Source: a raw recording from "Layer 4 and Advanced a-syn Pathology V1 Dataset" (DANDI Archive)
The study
The authors injected alpha-synuclein preformed fibrils (PFFs), which seed Lewy-like aggregates, into mouse primary visual cortex (V1) and imaged neuronal calcium in vivo, in layer 4 (Scnn1a-Cre:GCaMP8s mice, 3-6 months later) and at an advanced stage (Thy1-jRGECO1a mice, 11-13 months).

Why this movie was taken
It is one of many runs collected to follow V1 activity, not selected for its content. Live Scnn1a-Cre:GCaMP8s mouse 1159, 5 months after injection; the file does not say whether it received fibrils or was a control. The run is labelled DG, read as drifting gratings; stimulus times are not stored. Two-photon imaging of GCaMP8s, targeted mainly to layer 4 excitatory neurons; it brightens when they fire and does not label aggregates. Left: fluorescence, fixed contrast. Right: dF/F of the same field against each pixel's 30th percentile in this clip, 0% (black) to +50% (white); fine speckle is noise, embossed edges are tissue motion. Clip 0-59.6 s, 150 frames 0.4 s apart, each averaging 4 raw frames (10 Hz), excerpted from a 1500-frame run (raw frames 172-771); rigidly aligned, smoothed, no bleaching correction. Scale not recorded; the picture may be rotated or mirrored.

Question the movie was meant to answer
Which cells, if any, change in GCaMP8s fluorescence during the visual stimulation run, when, where, and are any changes shared between cells?

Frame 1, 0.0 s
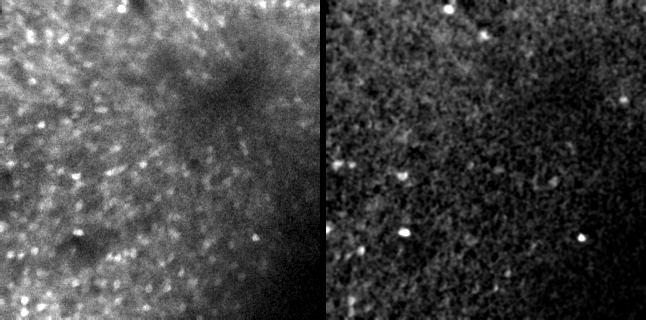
Layer 4 of V1 is the main cortical input stage for vision: excitatory neurons receive thalamic drive, excite one another locally and pass the signal mainly to layer 2/3, while inhibitory interneurons keep their firing sparse. Here GCaMP8s reports that firing. Spikes open voltage-gated calcium channels, calcium binds the sensor, and a cell brightens until the calcium is cleared, usually within about a second in other work, so a brief burst should fill only a few of these 0.4 s frames. The run probes which cells respond, probably to drifting gratings, in an animal that may or may not carry seeded alpha-synuclein; neither the sensor nor this frame can show aggregates.

At the start the population is sparsely active. Many small cell bodies are visible, some as rings, as expected when the sensor stays out of the nucleus, but only about ten stand clearly above their own baseline. They are scattered, including one next to a dark, probably vascular, shadow and a close pair elsewhere, with quiet neighbours between them. The surrounding neuropil shows only weak, uneven elevation. Broad dim areas probably reflect overlying vessels or poorer optical access, so silence there is hard to judge. One frame cannot separate stimulus-driven firing from spontaneous firing.

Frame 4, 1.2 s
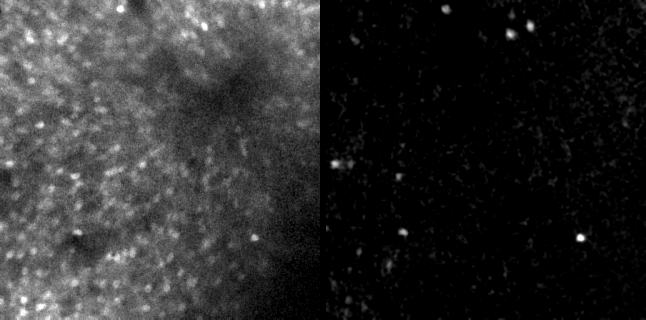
Activity changes hands between small sets of neurons while the surrounding tissue dims. Two neighbouring cells in the upper part of the field are barely raised at 0.4 s, then brighten together by 0.8 s and stay up at 1.2 s, just as a third cell nearby fades. Such paired onset could reflect common thalamic or recurrent input, though one coincidence cannot show it. Several cells active at the start, including the one beside the vascular shadow, dim over about a second, as expected when firing slows and calcium is cleared. An isolated cell in the darker region stays bright throughout, probably from continued firing.

The neuropil rises diffusely at 0.4 s, then falls below its reference level over most of the field by 1.2 s. Fewer active axons and dendrites could explain this, but so could axial movement or a general brightness shift, which would exaggerate the cells' decay. The new pair rose against that fall, so their activation is more secure. Stimulus locking remains untestable.

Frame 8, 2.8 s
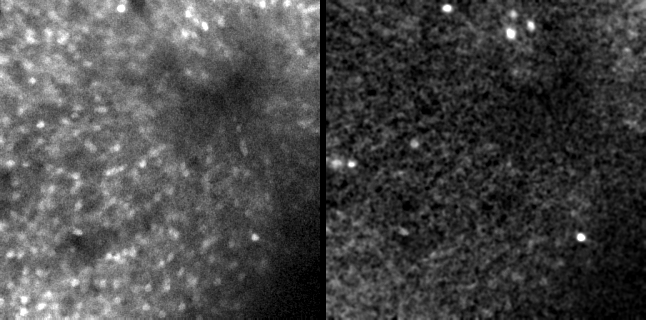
The layer 4 network moves from a quiet trough into a broader rise, while individual cells still follow separate time courses. The neuropil is lowest at 1.6 s, then climbs over most of the field through 2.8 s. Because these neurons' own axons and dendrites carry the sensor, this may be a shared rise in local activity, but axial movement or a brightness shift could also produce it.

Some cells exceed that rise. The cell near the upper vessel-like shadow jumps at 2.4 s, and one of the earlier pair strengthens by 2.8 s while its partner changes less, so the two are not strictly locked. At the left margin, one neighbour brightens from 2.0 s as the other weakens by 2.4 s. Another cell appears only at 2.8 s.

The cell beside the lower vascular shadow fades after 2.0 s against the rising background, making calcium clearance there more convincing. The isolated cell remains bright, consistent with sustained firing or repeated bursts.

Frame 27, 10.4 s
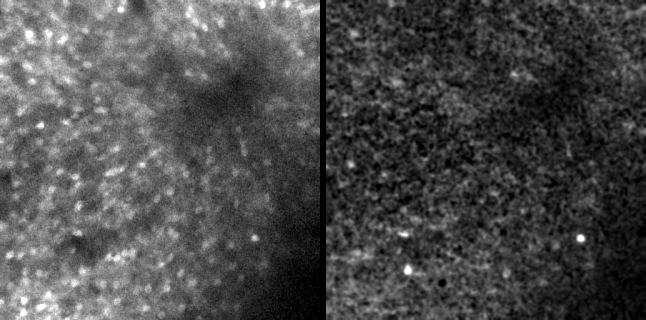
The early active set switches off unevenly, and brief, scattered activations replace it. The upper trio weakens by 4.0 s and is nearly at baseline by 5.2 s, although neuropil signal stays raised, so calcium clearance after their firing stops is the likeliest cause. Of the left-margin neighbours, one fades by about 6 s while the other dips at 4.4-4.8 s and then reactivates, staying raised to 10.4 s. Other cells brighten more briefly: a faint close pair at 6.4 s, one above the lower vascular shadow at 6.0-8.0 s and one in the lower field from 6.0 s. This turnover fits sparse, short bursts rather than one ensemble reactivating.

Two other cells outlast these bursts. The one by the upper vessel-like shadow stays high to about 8 s and is down by 9.2 s; the isolated cell never drops, implying prolonged firing or slow calcium handling.

Neuropil sags at 6.4 s, peaks across the field at 7.2 s, sinks by 8.8-9.2 s and rebounds at 10.4 s, the lower field leading at 10.0 s. Two cells near the lower shadow brighten then. The lower one is compact and already rising at 10.0 s, so it probably fired; the edge cell is exaggerated by a sub-pixel sideways shift.

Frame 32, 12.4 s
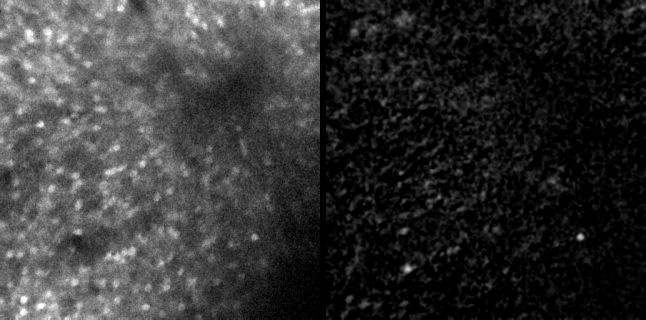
The layer 4 population goes quiet again, and one cell's transient looks like real firing. The cell below the lower vascular shadow keeps a compact, round signal through 11.6 s, then fades clearly at 12.0 and 12.4 s. That course fits a burst, or several bursts, sustaining calcium for over a second before clearance. The cell at the shadow's edge is less secure: its signal is flattened along the border and mostly gone by 11.6 s, and slight tissue displacement exaggerates it.

The neuropil stays raised until 11.2 s. It then drops first in the upper left at 11.6 s, while the opposite side holds on, and almost everywhere by 12.4 s. Waning shared activity is the likeliest reading, because most of the fall comes before the small sideways jump that draws diagonal streaks at 12.4 s, and cell outlines stay as sharp. The isolated cell dims too, losing about half its contrast against its own surroundings between 10.0 and 12.4 s, which favours slower firing and calcium clearance in that cell itself. No new group is convincingly recruited.

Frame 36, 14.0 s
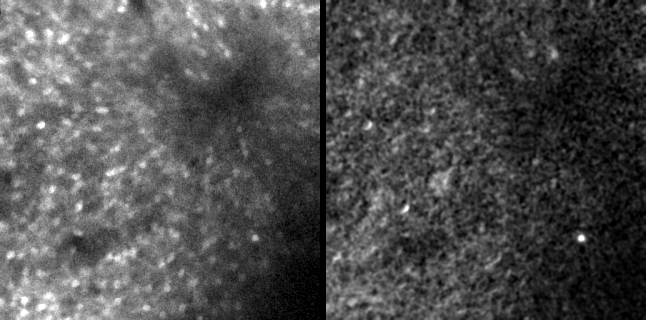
The layer 4 field passes through its quietest point and then brightens almost everywhere. Neuropil signal bottoms out around 12.8-13.2 s, starts recovering at 13.6 s and is about 10-15% above its floor by 14.0 s. Returning local activity is plausible, since axons and dendrites carry the sensor and other work in V1 finds neuropil signals coherent over at least 200 µm (PMC5519560); a general brightness change cannot be excluded. Movement is not enough: the tissue shifts sideways by about half a pixel, yet cell outlines stay as sharp as before. That shift does draw bright crescents along the same side of two cell bodies, so their shape is an edge effect, although weak firing in those cells remains possible. The cell at the lower shadow's edge is lost from the fluorescence image at the same moment.

The isolated cell strengthens from 12.4 to 12.8 s while its surroundings are darkest, favouring renewed firing on top of its sustained signal. The cell below the lower vascular shadow lingers, weakening through 13.6 s and merging with the brightened background by 14.0 s. That tail suggests some further spikes or slow calcium clearance.

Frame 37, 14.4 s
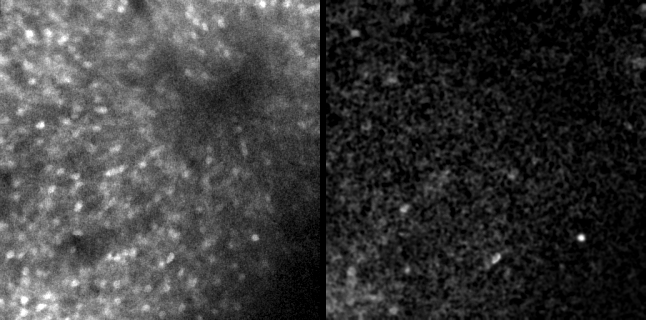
The shared rise of 14.0 s loses most of its height within one frame, as brief activity in fine processes could. Neuropil signal falls together over nearly the whole field, leaving a weak patch in the lower left. In other work jGCaMP8 sensors report strong neuropil signals, and calcium transients are particularly rapid in axons and dendrites (PMC10060165), so a fall over 0.4 s is not too fast for firing to have stopped. A brightness change remains possible; cell outlines keep the same sharpness, which gives no support to a change of focus. The stronger crescent fades to a faint partial ring as the sideways offset shrinks.

Against this fall, a few layer 4 cells stand out. Between the lower vascular shadow and the isolated cell, an elongated, ring-like profile brightens in the raw fluorescence too. It is either one neuron with a sensor-free nucleus or two touching cells, and new firing is likely, though one frame cannot confirm it. A cell near the upper left also emerges. One former crescent is now a compact spot, so that cell may be weakly active. The isolated cell stays bright, independent of the field-wide swing.

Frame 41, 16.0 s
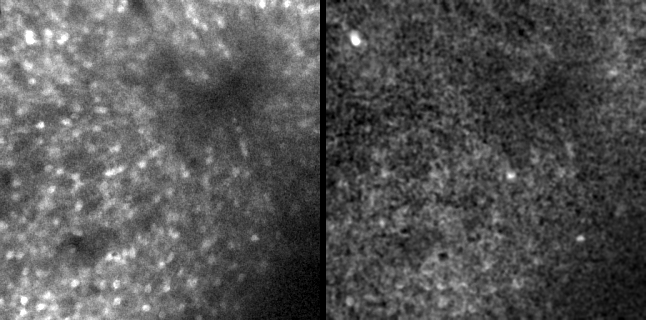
The layer 4 field sinks into another deep trough by 14.8-15.2 s, then recovers from the lower field upward, and one neuron clearly outgrows that recovery. The upper-left cell, only weakly raised through 15.2 s, brightens at 15.6 s and surges at 16.0 s, in raw fluorescence too. This build-up fits calcium accumulating over a burst and makes it the most secure new activation here. A cell at mid-field stands out only at 16.0 s, so its firing is provisional.

The elongated profile weakens at 14.8 s and is almost gone by 15.2 s, a decline over about 0.8 s that fits a short burst followed by calcium clearance. The former-crescent cell reappears as a compact spot at 15.6 s and is lost at 16.0 s, perhaps firing intermittently.

The isolated cell fades even as its surroundings rise, favouring reduced firing and calcium clearance. At 15.6 s the lower field has gained about 16-20% on the trough while the upper left has gained about 8%, and the tissue hardly shifts from 14.8 to 16.0 s. A regional rise in neuropil activity is therefore the best explanation, though a slight axial tilt cannot be excluded.

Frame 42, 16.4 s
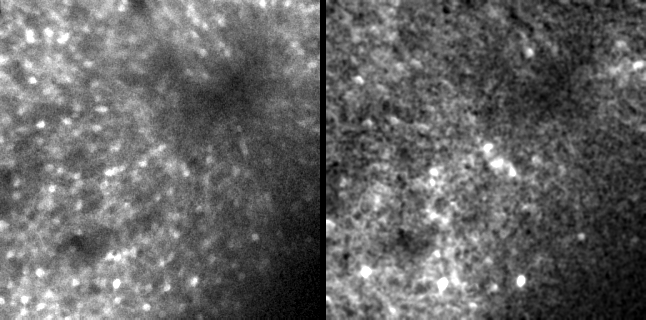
The layer 4 network recruits its broadest set of cells so far, with neuropil brightening around many of them. Three compact cell bodies light up across the lower field, in raw fluorescence too: the left and right ones abruptly, the central one still building. Two neighbours join the mid-field cell, whose persistence makes its own firing more likely, and smaller patches brighten between this trio and the lower vascular shadow. Shared thalamic drive amplified by local excitation could produce such a near-synchronous onset, whether visually driven or spontaneous. The tissue does shift sideways by under a pixel in this frame, but the cells are round, filled and far brighter than such a shift could make them, and the neuropil around them has been climbing since 15.6 s. Axial movement bringing other cells into focus remains a weaker alternative.

The upper-left cell is past its peak: its signal drops within 0.4 s but is still above its surroundings, the fall expected as calcium clears after a burst. The isolated cell stays weak as others rise, consistent with reduced firing.

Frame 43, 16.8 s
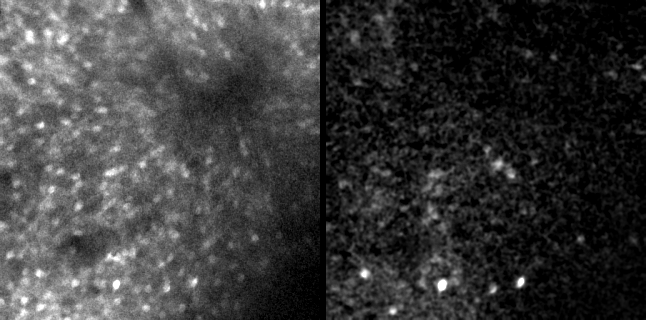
The layer 4 field drops sharply within one frame, leaving a small set of neurons that look like the core of the recruitment. The three lower-field cells stay compact and bright while the neuropil around them falls, so each now stands out more; the central one gains most. Calcium persisting or still building against a dimming background favours genuine firing over a brief focus change. Two smaller cells nearby, already faintly raised at 16.4 s, now stand out too, probably because their surroundings darkened rather than because they began firing.

The mid-field trio decays unevenly: one cell loses more than half its signal while its two neighbours remain raised, so their shared onset does not mean matched bursts. The patches toward the lower vascular shadow shrink to weak residues. The neuropil has risen over about 1.2 s and now loses more than half of that rise in 0.4 s, a pace compatible with the rapid calcium transients of axons and dendrites in other work (PMC10060165). Waning recurrent activity is therefore a sufficient explanation, although a small sideways shift accompanies the fall and a brightness change cannot be excluded.

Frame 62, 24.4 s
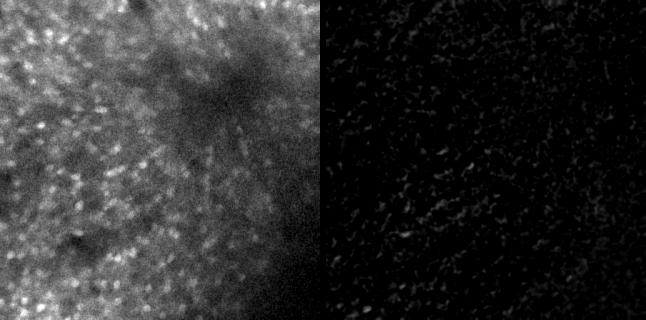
The lower-field recruitment winds down cell by cell while a separate upper-left cluster becomes active. The leftmost lower cell weakens by 18.0 s and is quiet by 19.2 s. The rightmost declines to near background by 20.8 s, whereas the central cell peaks only at 17.2 s, holds over half that level to about 21.6 s and fades by about 23 s. A signal lasting some 6 s outlasts a single brief transient and supports real, probably repeated, firing, though slow calcium clearance could contribute.

The mid-field pair subsides by about 18.0 s. Upper-left cells are already raised at 17.2 s and peak together at 18.8-19.6 s, so their activity overlaps the lower cells' decay rather than following it. Local shared input is plausible. Two of them linger to 20.8 s, and a lower-right cell is active at 19.2 and again at 21.6 s; only scattered faint cells remain by 22.0 s.

The field falls abruptly to one of its deepest troughs at 24.0 s and is still dark at 24.4 s. The diagonal streaks mark a half-pixel sideways shift, which cannot darken the whole neuropil, and cell outlines lose little sharpness. Reduced local activity or a brightness change fits better than displacement.

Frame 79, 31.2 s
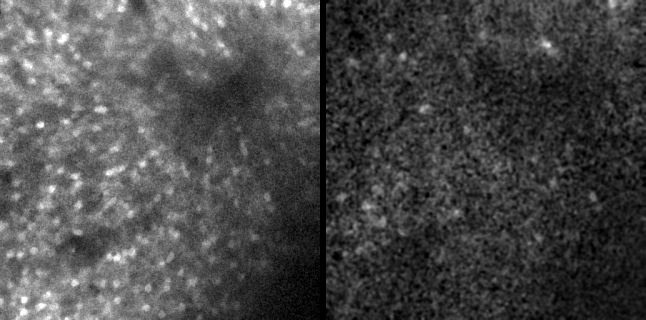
Layer 4 emerges from its deep trough in patches, and scattered neurons become active again within the recovering tissue. The neuropil is still dark at 25.2 s although cell outlines are sharp, so reduced local activity or a brightness change is likelier than blur. Recovery begins in the upper field at 26.0 s, is weak but general at 26.4 s, and collapses at 26.8-27.2 s. It returns at 27.6-28.0 s, strongest toward the lower right, and moves to the upper left at 28.4 s. The signal bottoms again at 29.6 s before nearly everything is raised at 31.2 s. Shifting patches of recurrent or incoming activity explain this more readily than one tissue movement, as the field hardly moves; axial drift remains possible.

A cell or close pair beside the broad upper shadow and a mid-left profile rise from 30.8 s and exceed the general rise at 31.2 s, so firing is probable. In the lower left, one cell is active from 29.2 s and others join it. One upper-left cell is faintly raised at 24.8-26.8 s and again at 30.0-31.2 s, which fits intermittent firing. Single cells at the left brighten only at 28.0 or 28.8 s. The cell at the lower shadow's edge is raised at 26.0-26.8 and 30.0-30.4 s without any shift, so it probably fires.

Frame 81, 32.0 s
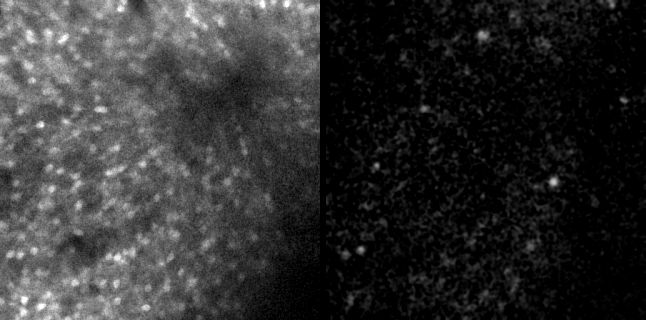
Layer 4 falls back into a trough within 0.8 s, yet a spatially scattered set of neurons becomes active against it. Neuropil dims over nearly the whole field by 31.6 s and is close to dark by 32.0 s, the lower field retaining slightly more. Waning recurrent activity may contribute, as may a general brightness shift; cell outlines stay as sharp, so focus need not have changed.

Two cells that were barely distinct at 31.2 s, one above the broad upper shadow and one well below it, emerge at 31.6 s and strengthen by 32.0 s. Left of the lower vascular shadow, one cell follows the same course beside a neighbour that has been raised since 29.2 s. Rising as the neuropil falls makes firing likely, and their near-synchrony could reflect shared input or chance. These three rising cells were also among those raised at 0 s, so some of the opening set has reactivated together. Two smaller cells appear only at 32.0 s, so they are provisional.

The cell or pair beside the upper shadow fades, as does the upper-left cell, consistent with calcium clearance. The mid-left profile persists but shrinks, strengthening the case that it really fired.

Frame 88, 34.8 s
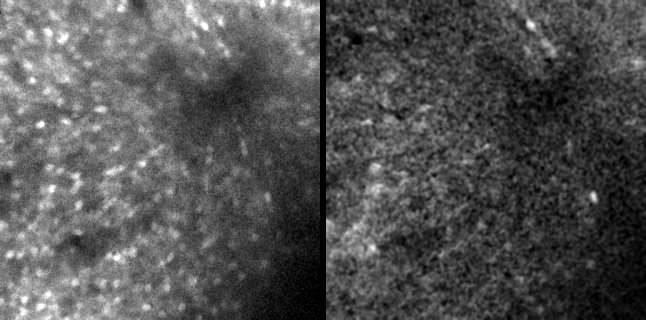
Layer 4 stays mostly in its trough until 34.0 s while individual neurons fire in turn, then signal returns across the field. The cell well below the broad upper shadow stays raised at 32.4 s and fades to a trace by about 34 s, supporting real firing followed by calcium clearance. The cell above that shadow and the lower-left pair weaken sooner. Two separate cells stand out at 32.8 s but are largely gone by 33.6 s, consistent with brief bursts; others near the lower middle appear at 33.6 s and are almost lost by 34.0 s.

A neuron near the dark margin emerges at 33.2-33.6 s, weakens, then brightens strongly at 34.8 s, also in raw fluorescence, so renewed firing is likely. Neuropil recovers first on the left at 34.4 s, then nearly everywhere. The tissue moves only about a quarter of a pixel and cell outlines stay as sharp, so shared activity or a brightness change explains the rise better than movement. Of the two signals beside the upper shadow, the lower was already raised from 33.2 s and is probably active. The upper one, at the position of one of the trio cells active in the first seconds, appears only now and is provisional.

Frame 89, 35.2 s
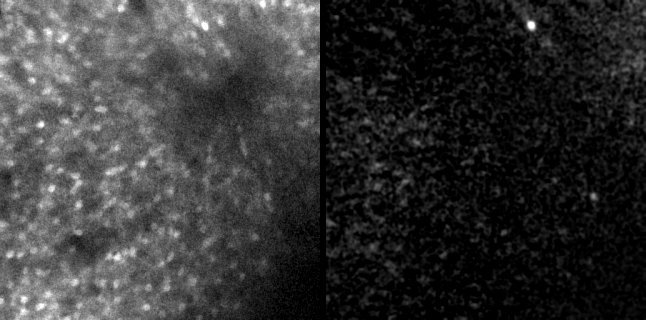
One layer 4 neuron beside the broad upper shadow is now clearly firing, while the rest of the population drops back toward baseline. Its signal has become a compact, round spot that is brighter against a much darker background, and it has brightened in raw fluorescence too. Calcium building up over a burst explains this well. Its position matches one of the upper trio cells active in the first seconds, so it has probably reactivated after about 30 s of near silence. Its elongated neighbour fades to a trace, but that cell was raised before the swing at 34.8 s, so it had probably fired as well.

The neuron near the dark margin weakens but stays visible, consistent with calcium clearance after its burst. Neuropil falls almost everywhere within 0.4 s, with faint remnants at mid-left and the upper right edge. The tissue barely moves between the two frames, so it is not settling back from a displacement; waning local activity, or a general brightness change, is left as the explanation. The left-side patches that vanish with it lasted at most two frames and are not secure activations of single cells.

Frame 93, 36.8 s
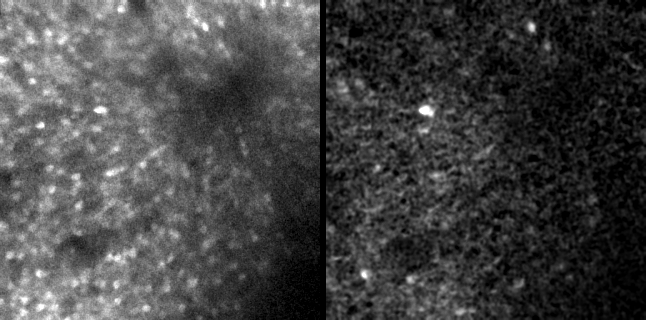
One layer 4 neuron at mid-left builds up to a strong response while the cell beside the broad upper shadow holds a lower, sustained one. The mid-left profile is faint at 36.0 s, slightly clearer at 36.4 s as neuropil darkens, and surges at 36.8 s, in raw fluorescence too. That growth fits calcium accumulating over a burst, although it could be two touching cells. The upper cell peaks at 35.2 s and then keeps about three quarters or more of its contrast through 36.8 s, consistent with continued firing. Its neighbour is again weakly raised from 35.6 s, even through the trough, so it too is probably active. The dark-margin neuron fades out.

Neuropil rises at 35.6 s, sinks by 36.4 s and rebounds at 36.8 s. The tissue jumps sideways by slightly more than half a pixel at 36.8 s, drawing streaks and hiding the cell at the lower shadow's edge. That cannot account for the broad neuropil rise, and the mid-left surge is just as strong once the jump is allowed for. A lower-left cell appearing only then is provisional; its neighbour, faintly present since 35.6 s, is more credible.

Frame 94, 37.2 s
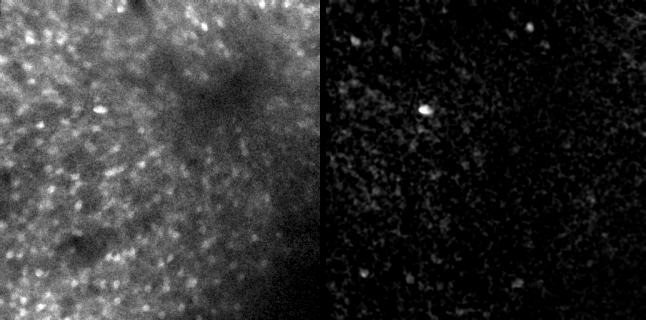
The mid-left layer 4 neuron holds its response while the tissue around it drops back, which makes real firing more secure still. Its signal stays compact and nearly as strong, in raw fluorescence too. Ongoing spikes, or calcium not yet cleared, could sustain it.

Neuropil falls almost everywhere within 0.4 s, keeping only a weak residue on the left. The tissue remains displaced by about a third of a pixel rather than returning, and cell outlines stay as sharp, so this is not explained by settling. Reduced local activity can produce it, since calcium in fine axons and dendrites falls quickly in other work (PMC10060165); a general brightness change is also possible.

Both lower-left cells dim but persist, so the provisional one now looks probably active. A weak cell farther along the lower field also remains. The cell beside the broad upper shadow stays raised, with its neighbour faint. One upper-left cell newly emerges against the falling background, favouring a fresh burst, though one frame cannot confirm it.

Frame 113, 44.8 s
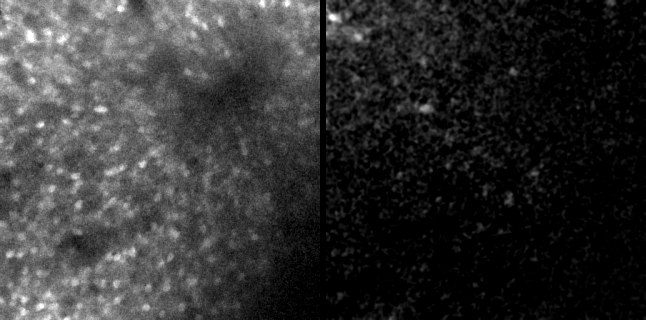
The mid-left layer 4 neuron winds down from its strong response, then becomes active again after a near-silent spell. Its signal drops by 38.4 s, lingers at about half its peak or less through 40.8 s and is barely detectable at 42.4-43.6 s. Such a tail suggests late spikes or slow calcium clearance. Its return at 44.4-44.8 s probably reflects a second, smaller burst, although the surrounding neuropil has risen too.

The cell beside the broad upper shadow stays visible to 40.8 s, even through the deep trough at 38.4 s, and is lost by 43.6 s, consistent with prolonged firing. The lower-left cells fade by 39.6 s. A close pair or patch at the left stands out only around 40.4-40.8 s, so it is provisional. The strongest new activation is a mid-field cell toward the right: it rises at 43.6 s, is bright at 44.0 s while the neuropil around it falls, and has lost more than half its contrast by 44.8 s, a clear short burst. An upper-left cell brightens at 44.8 s with a neighbour nearer the corner, perhaps sharing local input.

The weak neuropil signal favours the right side at 43.2-43.6 s but the upper left at 44.4-44.8 s. Little sideways movement accompanies this, so shifting local activity is plausible; slight axial tilt remains possible.

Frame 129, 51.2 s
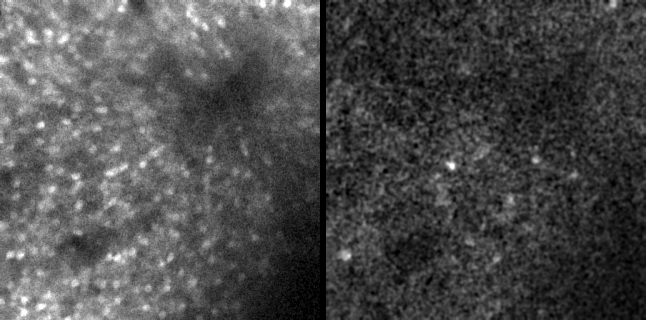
Layer 4 activity passes from the upper and left cells to a small mid- and lower-field set, each cell following its own time course. The mid-left neuron dims by 46.0 s and is nearly lost by 48.0 s, fitting a brief, smaller second burst. A cell on the edge of the broad upper shadow peaks at 46.8 s; it lies apart from the one active there at 35-41 s and has been weakly raised since 44.4 s. An upper-left cell follows at 48.0 s; both then fade, consistent with calcium clearance.

One mid-field neuron is only faint at 48.0 s but strong by 48.8-49.2 s. It stays bright through the near-dark trough at 50.0 s and strengthens again at 51.2 s, so sustained or repeated firing is likely. A cell farther right stays weakly active alongside it. The cell below that one, which had burst at 44.0 s, fires again at 48.0 s. The elongated lower-field profile first seen at 14.4 s is bright at 48.8-49.6 s too, so both cells repeat. At the lower-left margin, one of two adjacent cells brightens at 46.8 s and the other at 51.2 s, so neighbours need not share timing.

Neuropil dips at 46.0 and 50.0 s and is broadly raised at 51.2 s; shared activity and a brightness change cannot be separated.

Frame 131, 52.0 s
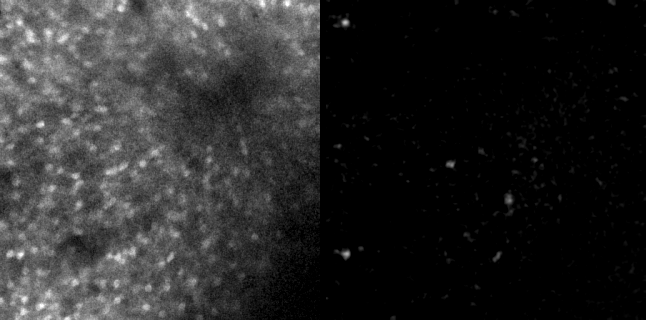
Layer 4 drops into another deep trough, and the few neurons still raised against it are the best candidates for real firing. The lower-left margin cell strengthens at 51.6 s while the neuropil around it falls, and is only slightly weaker at 52.0 s. This makes the burst noted at 51.2 s more secure. The strong mid-field neuron declines through both frames but remains visible, fitting slowing spikes after prolonged activity. Its weak companion farther right is nearly lost, whereas a cell below that one persists and stands out mainly because its surroundings darken. Near the upper-left corner, another cell becomes distinct only at 52.0 s, so a fresh burst is likely but provisional.

Neuropil dims first in the upper left, lingers on the right at 51.6 s, and is almost dark everywhere by 52.0 s. Waning local activity fits this uneven course. The tissue also shifts sideways by just over half a pixel at 52.0 s, which may alter the apparent outline of the lower vascular shadow, but a shift that small cannot darken the whole field. A general brightness change could still deepen the trough.

